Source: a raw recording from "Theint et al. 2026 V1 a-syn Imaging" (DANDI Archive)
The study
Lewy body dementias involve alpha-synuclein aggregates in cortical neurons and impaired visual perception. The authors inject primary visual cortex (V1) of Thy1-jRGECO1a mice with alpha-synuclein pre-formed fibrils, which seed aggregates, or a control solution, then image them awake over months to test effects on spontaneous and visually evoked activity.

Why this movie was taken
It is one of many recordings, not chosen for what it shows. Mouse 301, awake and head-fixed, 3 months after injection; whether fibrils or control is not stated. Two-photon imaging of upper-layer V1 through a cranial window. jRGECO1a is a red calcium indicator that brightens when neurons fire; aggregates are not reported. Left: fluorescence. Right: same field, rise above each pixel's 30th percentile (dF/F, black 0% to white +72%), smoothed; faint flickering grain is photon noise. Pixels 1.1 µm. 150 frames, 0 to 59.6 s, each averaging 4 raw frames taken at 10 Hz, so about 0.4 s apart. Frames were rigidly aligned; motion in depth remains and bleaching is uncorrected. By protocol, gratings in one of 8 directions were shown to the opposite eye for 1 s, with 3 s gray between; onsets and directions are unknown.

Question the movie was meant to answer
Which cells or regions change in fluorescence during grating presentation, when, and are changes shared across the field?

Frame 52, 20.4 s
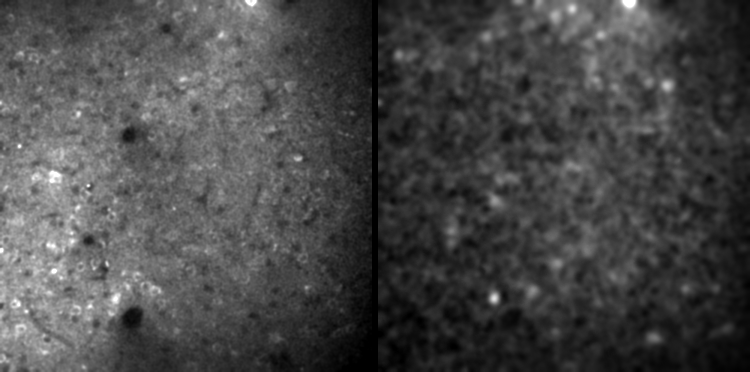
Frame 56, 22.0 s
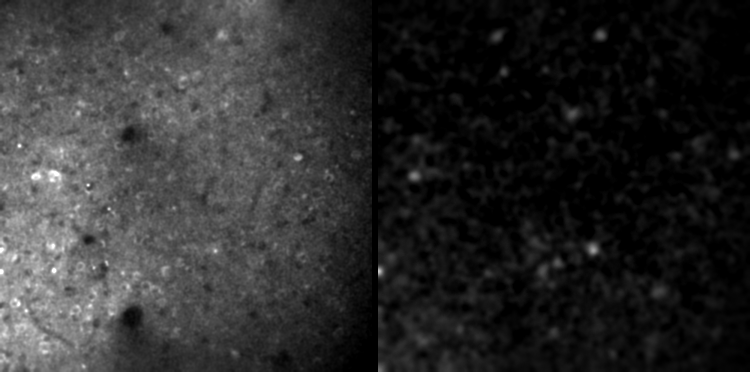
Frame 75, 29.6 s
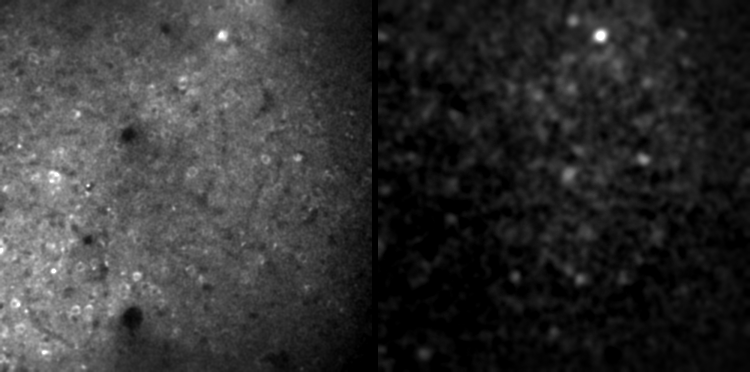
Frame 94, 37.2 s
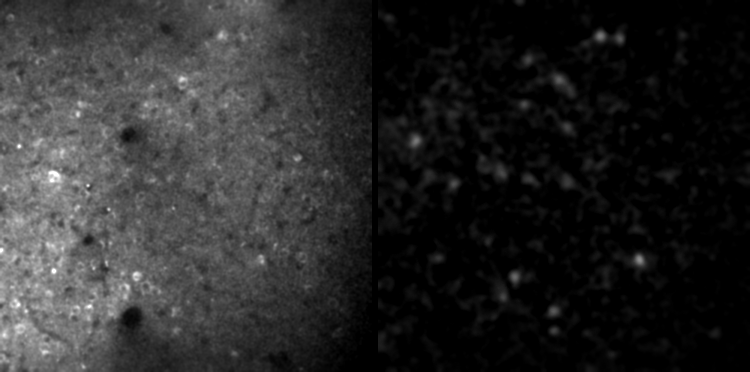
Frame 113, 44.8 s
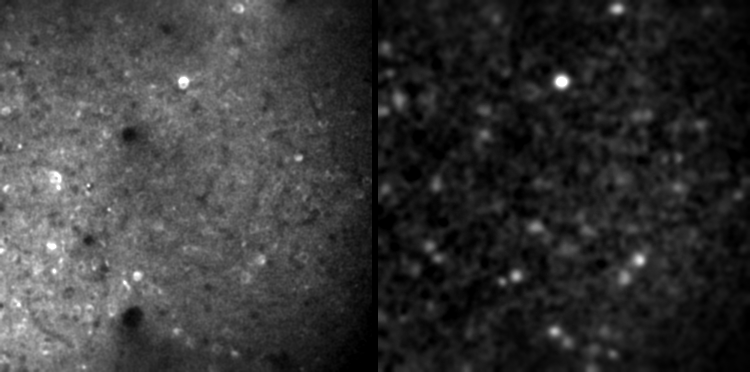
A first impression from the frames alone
A neuron fires late in the cycle, before the next shared rise, and only from the middle of the recording. Seen: this soma is very bright at 27.2, 35.6, 43.2 to 44.0 and 47.6 s, fires at 31.2 s and is weak at 23.2 s, while neuropil is mostly low. These are phases of about 3.2 to 4.0 s, distinct from both the shared response and the 2.4 s set. It was not noted as active in the first five cycles and it skips some later ones. The neuron by the lower vessel joins at 27.2 and 43.2 s. Inference: with a fixed 4 s interval the next grating is predictable, so firing before it could be temporal expectation, or one link in a sequence of cells tiling the gray period. A very slow rebound, movement, or spontaneous bursts that happened to fall there are simpler explanations.

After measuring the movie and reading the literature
A neuron firing as the grating ends
One neuron in a mouse's visual cortex fired at nearly the same moment of the 4 s stimulus cycle on eight trials in a row, and comparison with two other mice puts that moment near the end of each grating, so it is probably not firing in expectation of the next one.

The neuron is real. A ring-shaped soma beside the upper vessel brightens by as much as 115%, and from 19 to 48 s it does so in 8 of 15 cycles, all consecutive and at nearly the same moment, the first being a weak bump. A soma by the lower vessel joins on several. The tissue around the cell stays in register, so it did not drift into focus. It is not wholly silent otherwise: only 10 of its 18 bright frames fall at this phase.

What does not hold is the clock. The first reader took the broad brightening of the field as the grating response. Onsets are not in the file, and running and pupil are not available, so the decisive tests cannot be run. But onsets leave a trace: with eight directions in repeating order, the pattern of active cells should resemble that of eight trials earlier only while cells report direction. It does so at one phase in 4 of 4 grating movies and in 0 of 2 black-screen movies, and random halves of the cells agree in 289 of 300 draws. Counted from the start of recording, the pattern matches two of three other mice, and in this movie only around 2 s in the cycle. The neuron peaks about 1 s later, near the end of a 1 s grating, about 3 s before the next response.

So a late or OFF response is the best reading, and expectation is unlikely. Onset is still inferred. The effect in this mouse is the weakest of four, a coarser analysis missed it, a shift of four trials fits one mouse equally well, and the 1-month mouse does not match.

Why the run lasts eight trials is untested. Eight other cells of this phase were active in 29 of 64 cell-trials inside it and 8 of 56 outside, but the boundary is not sharp. Image stability falls in the frames when the neuron fires, even with cells masked, so movement or arousal is a serious candidate.

Could processing make this? Four-frame averaging gives exactly ten frames per 4 s cycle, so it cannot create a beat, but it blurs ON from OFF. Rigid alignment leaves depth motion. A one-minute excerpt shows one spell only, and the cell was selected by eye.

Nearest in print, V1 cells active about 300 ms after gray onset, and untrained ramps before the next stimulus, are described (PMC10849505); a recent study attributes such ramps to relaxation from stimulus responses (PMC13496207). The source paper could not be opened. What is left as new is one unexplained eight-trial run in one cell.

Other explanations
1. Temporal expectation of the next grating: about 5%. For: tight 4 s spacing. Against: fires about 3 s before the next direction-specific response; stops although stimulation continues.
2. Late-sustained or slow ON response rather than a true OFF response: about 30%, inside the 70% above. 0.4 s frames and indicator kinetics cannot separate them; the rise is small at 26.8 s (about 0.2) and large at 27.2 s.
3. Link in a sequence tiling the interval: about 10%. Locked cells cluster at three phases (evoked, about +1 s, +2 to +3 s) rather than evenly, but three clusters are not a formal test.
4. Movement-linked bursts: about 15% as the sole cause, and a leading candidate for the gate. For: image stability falls when A fires even with cells masked (r=-0.38; -0.64 in late-phase frames). Against as sole cause: eight events at one phase of a 4 s cycle; mean stability is not lower at phase 3.2-3.6 s. Movement time-locked to gratings is not excluded.
5. Spontaneous bursts by chance: about 5%. p=0.007 is uncorrected and the cell was chosen by eye.
6. Focus drift: under 5%.
Direction tuning: the eight active trials are eight consecutive slots, hence all directions if the 8-trial repeat holds, and 7 of those slots are silent on their other showing in the clip.

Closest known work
Nearest: PMC10849505 (opened, passages). Mouse V1 L2/3, gratings. A subpopulation is activated about 300 ms after gray onset; another ramps toward the next sequence but is present at baseline and unchanged by training. Same: cells active soon after stimulus end, and anticipation-like activity that needs no learning. Differs: 250 ms elements, 800 ms gray, trial averages. Left as new: only the run of 8 consecutive active trials in one cell, which is untested as to cause.
PMC13496207 (opened, opening and passages): pre-stimulus ramps in medial visual and parietal cortex reflect relaxation from stimulus responses, not prediction. Same question with the controls this movie lacks. Differs: areas PM and PPC, 0.2 s audio-visual stimuli, shorter intervals.
PMC4537103 (opened, passages): a grating flash evokes early and long-delayed V1 responses, the latter lasting about 2 s. Resembles the late-gray shared rise. Differs: flashes, not 1 s drifting gratings.
PMC9512619 (opened, passages): fidgets affect about 47% of visual cortical neurons; relevant to the movement rival.
PMC6296521 (opened, passages): multiunit V1 at 1-7 s intervals; no matching cell type in the passages read.

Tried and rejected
Light leak as a timing marker: vessel-core brightness follows the field, not usable. Aligning mean field brightness across mice by recording time: weak (p=0.046 for four, 0.063 for three); aligning mean cell activity failed (p=0.16, 0.42). Coarse-window lag analysis missed the effect in this movie; frame-level phases found it. Simple group gating: direction of effect present, block position not sharp. Finding the same cell in black-screen movies: fields do not match. First segmentation ran out of memory.

